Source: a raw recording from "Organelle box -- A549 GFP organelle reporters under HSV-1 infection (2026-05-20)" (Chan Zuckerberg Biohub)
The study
Live A549 human lung adenocarcinoma cells, each well carrying one GFP-tagged organelle marker, were left uninfected or infected with mCherry-tagged herpes simplex virus 1 at MOI 3 and imaged every 3 h on a spinning-disk confocal.

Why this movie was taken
It is one of 9 uninfected control fields with the GOLGA2 marker (well A2), for comparison with 16 infected fields (well B2). It was not chosen for what it shows. Top left: GFP-GOLGA2 (Golgi apparatus), the archive's maximum projection, which may not span the cells' whole depth. Top right: label-free phase, one plane. Bottom left: viral mCherry channel, one plane; no virus was added to this well. Bottom right: Hoechst (DNA), one plane. Eight frames, at 0 to 21 h after virus was added to the infected wells; 0.349 µm per pixel. Fluorescence is reduced in size, shown at gamma 0.7 with fixed contrast, and can saturate. Bleaching, drift and focus are uncorrected. Cells can move, divide or detach unseen between frames. Fields of one well may overlap and are not independent replicates.

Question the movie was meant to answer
Without infection, do the Golgi marker, nuclei, cell outlines and cell number change over 21 h, and how, as a baseline for the infected wells?

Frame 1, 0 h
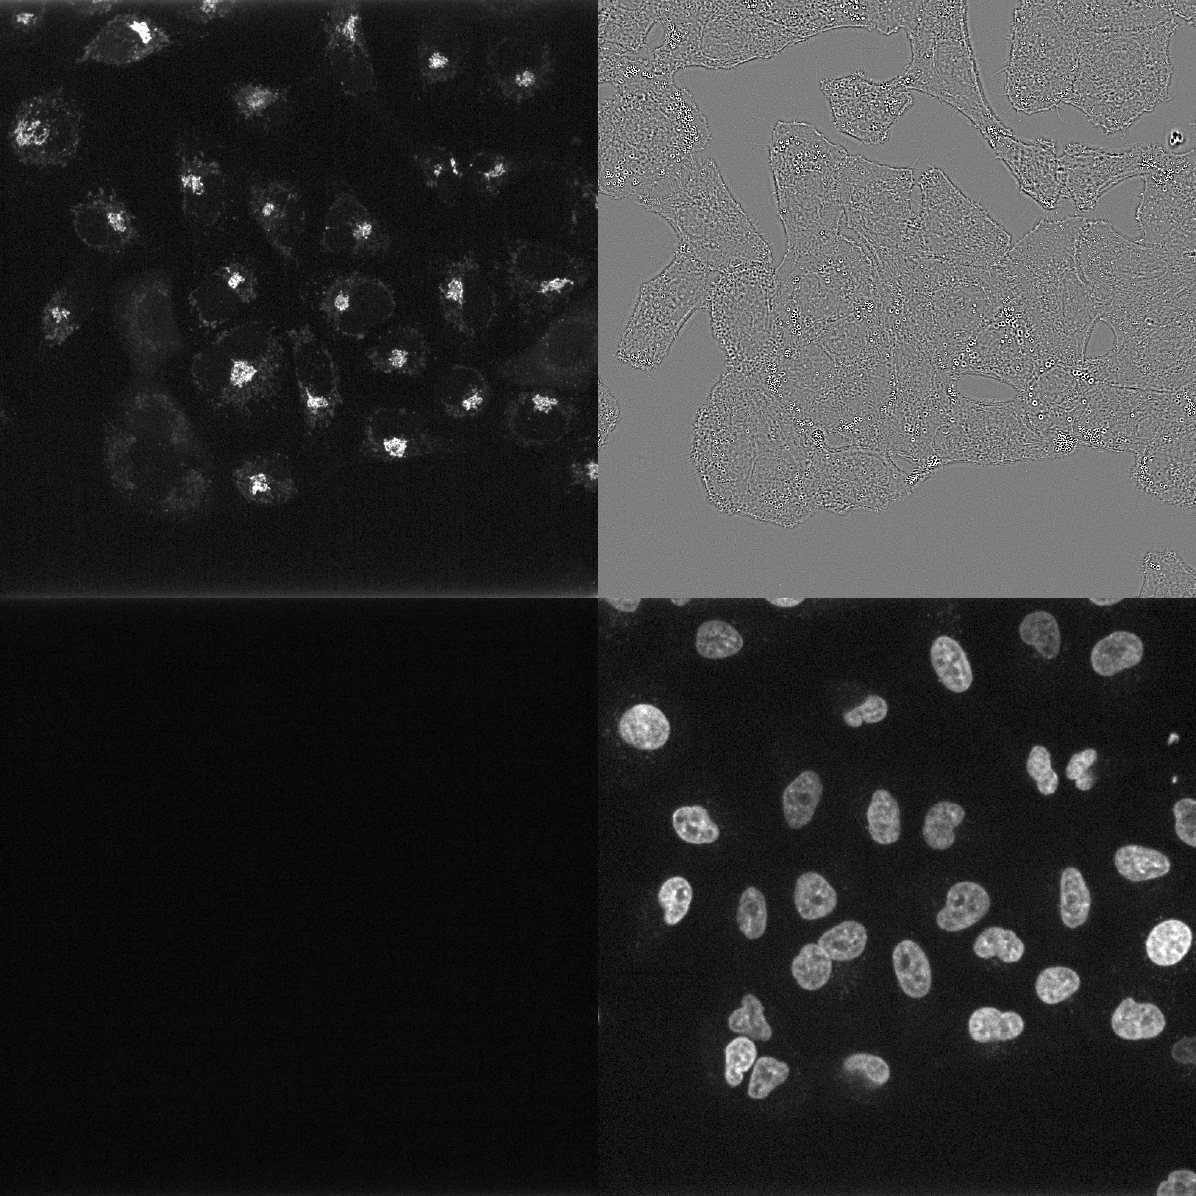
These are A549 lung epithelial cells growing as flat, joined islands with bare substrate still free to spread into. GOLGA2 (GM130) is a matrix protein on the cis-Golgi that helps tether incoming vesicles and link stacks into a ribbon. In other mammalian cells, dynein gathers those stacks along microtubules near the centrosome, and the ribbon comes apart at mitosis and reforms in the daughters. HSV-1 uses Golgi-related membranes for its envelope and glycoproteins, and is reported to fragment and disperse the Golgi in Vero and HEp-2 cells [PMC5572415]. This uninfected field tests how much Golgi shape, nuclei and cell number change without virus.

At 0 h, most cells are in interphase with an assembled Golgi: GOLGA2 forms one compact, knotted cluster beside or over the nucleus, with finer puncta around it. A few cells show only weak, diffuse signal, probably from low marker expression or a Golgi outside the projected depth, so dispersal cannot be assumed. One such area holds three close nuclei, but GOLGA2 haze lies in three patches, one on the outer side of each nucleus, so these are probably three tightly packed cells rather than one multinucleate cell. About 35 nuclei, counting those cut by the edge, have textured chromatin and dark nucleoli; several are lobed, and none shows clear mitotic chromosomes. Small DNA fragments beside a shrunken refractile body suggest one dead cell. The mCherry channel is blank, as expected without virus.

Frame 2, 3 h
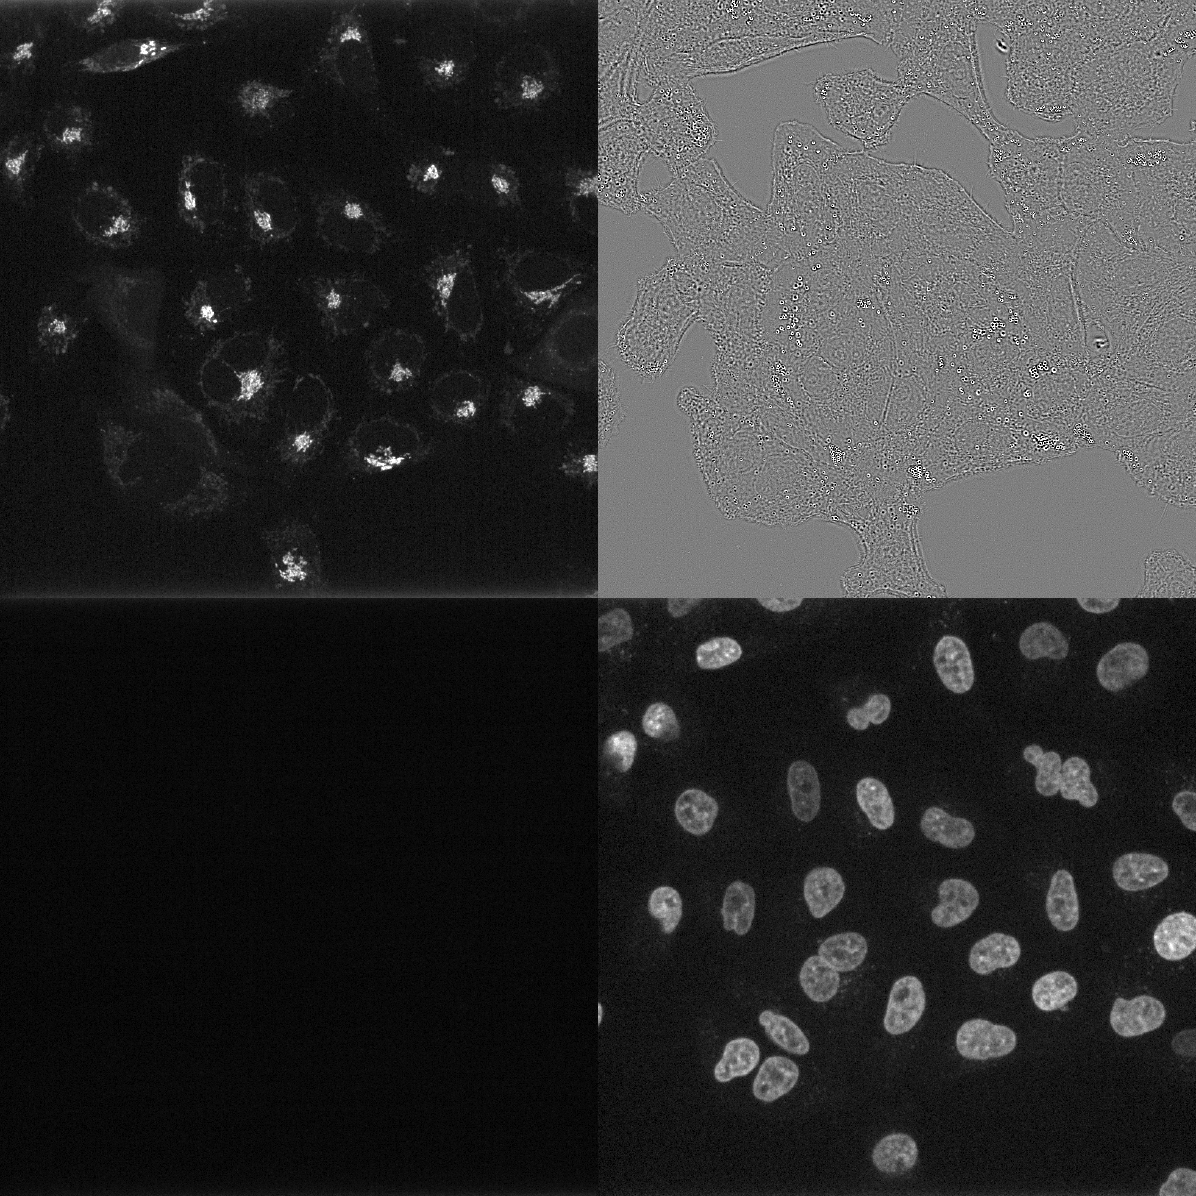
Over these three hours the cells spread and migrated, and one probably divided, all with an assembled Golgi. The large, round, bright nucleus near the upper left, which had a broad, loose Golgi at 0 h, has been replaced by two smaller neighbouring nuclei, each with its own compact GOLGA2 cluster. That cell was probably in late G2, when in HeLa cells the Golgi ribbon is already being unlinked [PMC13025926], then passed through mitosis unseen. If so, its Golgi was shared out and rebuilt within 3 h, so a loosened Golgi need not mean infection.

The cell at the island's lower edge crawled about two nuclear lengths onto bare substrate, still joined to its neighbours, and its Golgi travelled with its nucleus. Neighbouring cells closed the two small gaps inside the island. Elsewhere, GOLGA2 stays compact, though a few ribbons stretched along the nuclear rim, showing normal remodelling. Lobed nuclei persist without virus. The three close, weakly marked nuclei stayed together, but each keeps its own patch of GOLGA2 and a faint border now runs between the upper one and the other two, which again favours separate cells. Viral mCherry remains absent.

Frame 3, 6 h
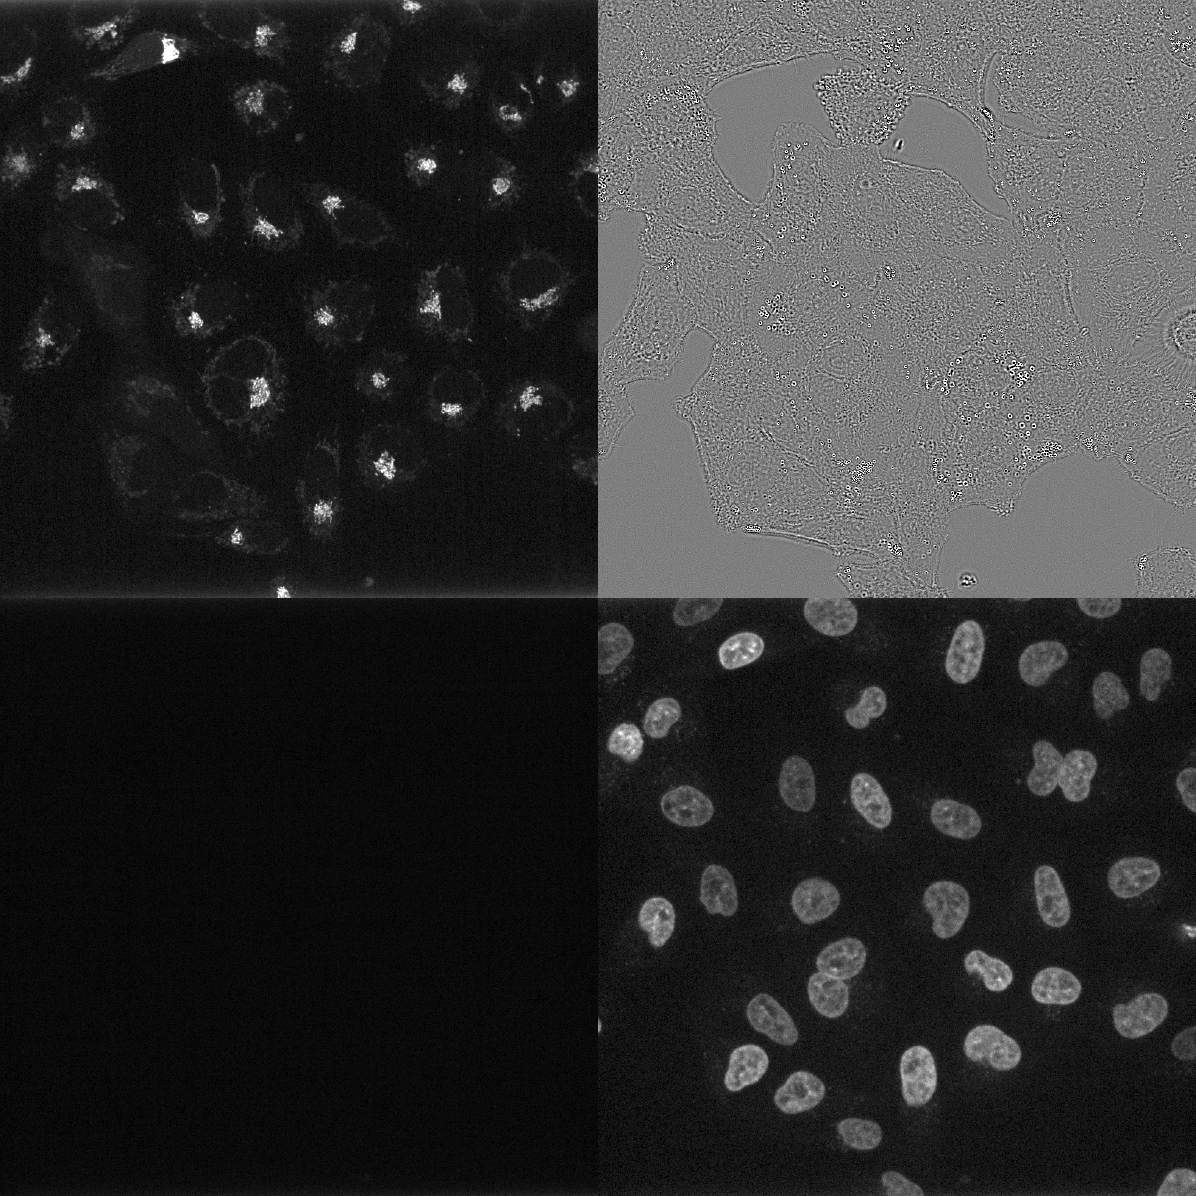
The cells keep cycling, and one is now caught in mitosis. At the right edge, the cell with the large, round, bright nucleus at 3 h has rounded up, and its DNA has condensed into a small, intense mass. That order supports the G2 reading given to the similar cell earlier. Its GOLGA2 was already faint, so Golgi breakdown cannot be judged here. Near the upper right, two smaller nuclei replace one large one, each with nearby GOLGA2, so another division probably finished unseen. The two nuclei at the lower edge could be daughters, or one may have crawled in.

The island is still spreading: gaps narrow, and one cell near its lower margin moved about a nuclear length toward bare substrate with its Golgi on the leading side, as in polarised migration. The branched nuclear lobes on the right smoothed out, so such deformation is reversible. The three close, weakly marked nuclei have moved apart, and a long, continuous cell border now separates the upper one from the lower two, so at least that nucleus belongs to its own cell. Most Golgi remain compact, and viral mCherry is absent.

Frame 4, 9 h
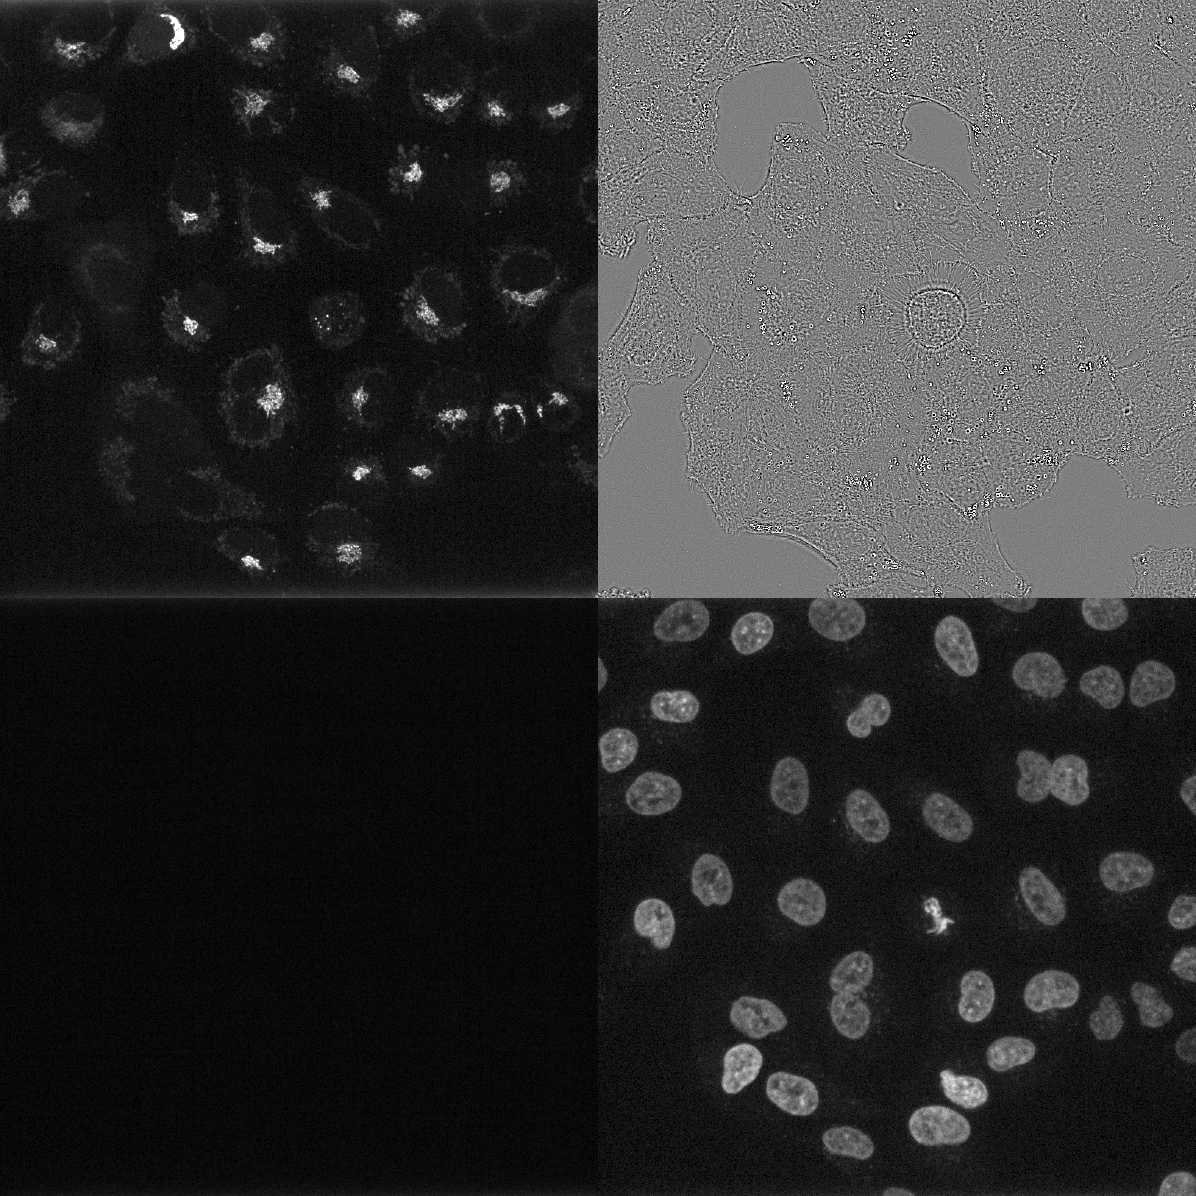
The Golgi is now seen coming apart in mitosis. Near the island's centre, a cell that had a compact GOLGA2 cluster at 6 h has rounded up, held by radiating retraction fibres. Its DNA is condensed but irregular, as in prometaphase or an unaligned metaphase, and its GOLGA2 is scattered puncta in a diffuse haze. In other mammalian cells, CDK1 phosphorylates GM130, which blocks vesicle fusion [PMC6754406], and phosphorylated GRASP proteins stop holding the membranes together [PMC6660245]. Uninfected cells can therefore mimic viral Golgi dispersal, so DNA state must be checked.

DNA state may not settle every case. At the upper left, an interphase cell lost its compact cluster for a broad haze around one side of the nucleus, with total GOLGA2 signal little changed. Its neighbours' Golgi stay sharp, but blur in that one cell cannot be excluded.

Dispersal at mitosis reverses quickly. The right-edge mitotic cell has probably divided, leaving two small nuclei. Two more single nuclei, at lower right and near the lower margin, have each given way to a smaller pair with assembled GOLGA2 arcs or clusters, so these cells probably divided and rebuilt their Golgi within 3 h.

Neighbours keep spreading into the upper gaps. Two touching nuclei left of centre share one GOLGA2 network, suggesting a binucleate cell. Viral mCherry stays absent.

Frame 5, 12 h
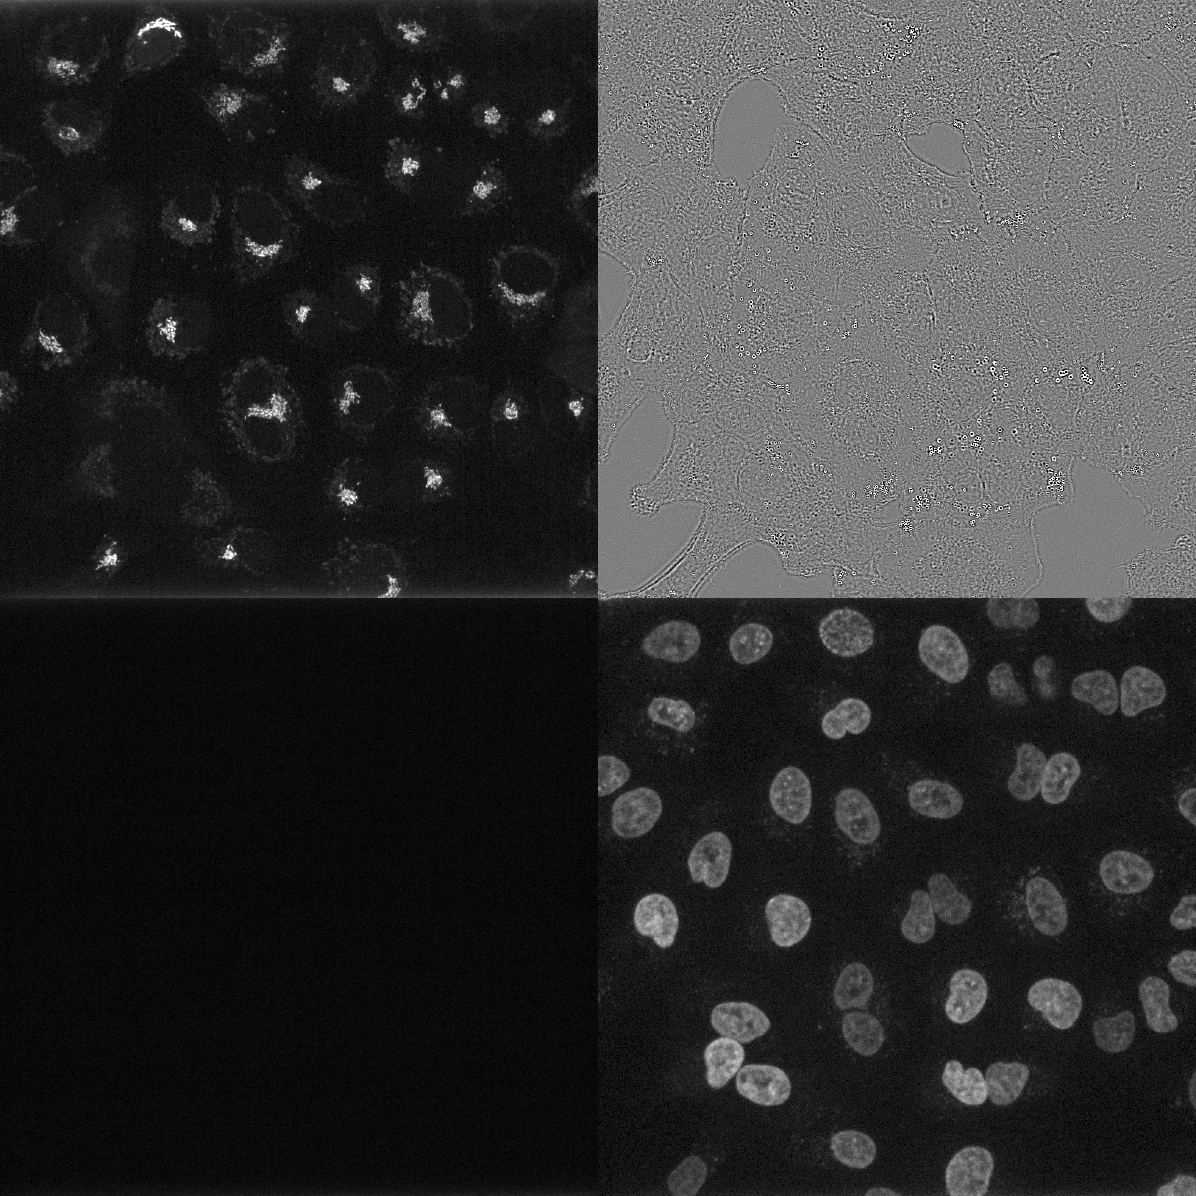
The Golgi that came apart in mitosis has been rebuilt. The central cell has divided, its rounded body has flattened back into the sheet, and its two daughter nuclei each carry a compact GOLGA2 cluster. These clusters lie on opposite outer sides of the nuclei. Falling CDK1 activity and phosphatases probably let the fragments fuse, while dynein gathers them. Near the upper right, one large nucleus gave way to two small, irregular ones with GOLGA2 still in several pieces, probably a younger pair midway through reassembly. At lower right, the earlier daughters' arcs have drawn into tight clusters, as expected of later maturation. The interphase cell at the upper left, hazy at 9 h, has a compact cluster again without dividing, so that change was transient.

Another cell may be entering mitosis: at the top, a large nucleus has turned round and finely speckled, suggesting late G2 or prophase, while its GOLGA2 has spread.

The gaps keep closing, and a cell has entered at lower left. The three weakly marked nuclei touch again, but each still has its own patch of GOLGA2, so contact between nuclei in this packed sheet does not by itself mean a shared cell. Viral mCherry is absent.

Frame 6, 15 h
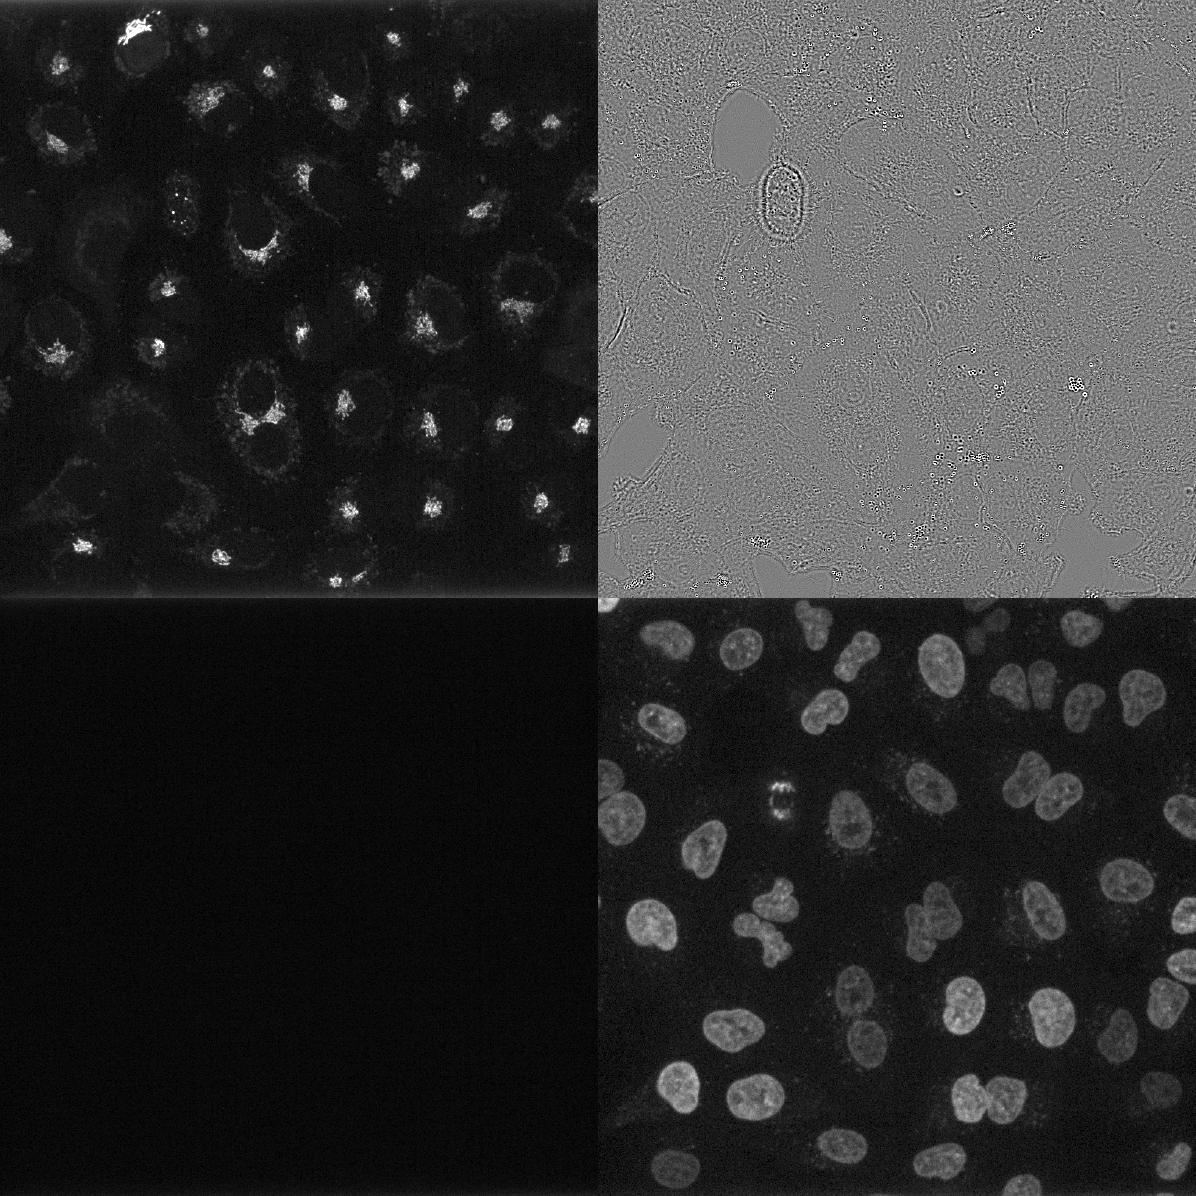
The cells are still dividing, and one is caught in anaphase. Left of the upper centre, a cell with a compact GOLGA2 cluster at 12 h has rounded and elongated. Its sister chromatids have parted into two sets along that long axis, but a strand of DNA still lies between them along one side, probably a chromatin bridge or lagging chromosome arm, so this division may be imperfect. GOLGA2 remains a few bright puncta in haze. Its Golgi is therefore still fragmented as the chromosomes separate, ready to be shared between daughters; fusion probably waits until CDK1 activity has fallen further.

The speckled nucleus at the top has given way to two lobed nuclei with tight GOLGA2 clusters on opposite outer sides, supporting the late-G2 or prophase reading. Below the anaphase cell, another nucleus has become a deeply lobed pair, each with its own cluster. The younger upper-right pair has gathered its pieces.

The shared GOLGA2 network between the two nuclei left of centre persists, supporting a binucleate cell. One of the three weakly marked nuclei moved away with its own GOLGA2 haze, as expected of a separate cell. Most gaps have closed or narrowed, leaving about 4% of the field bare, and viral mCherry is absent.

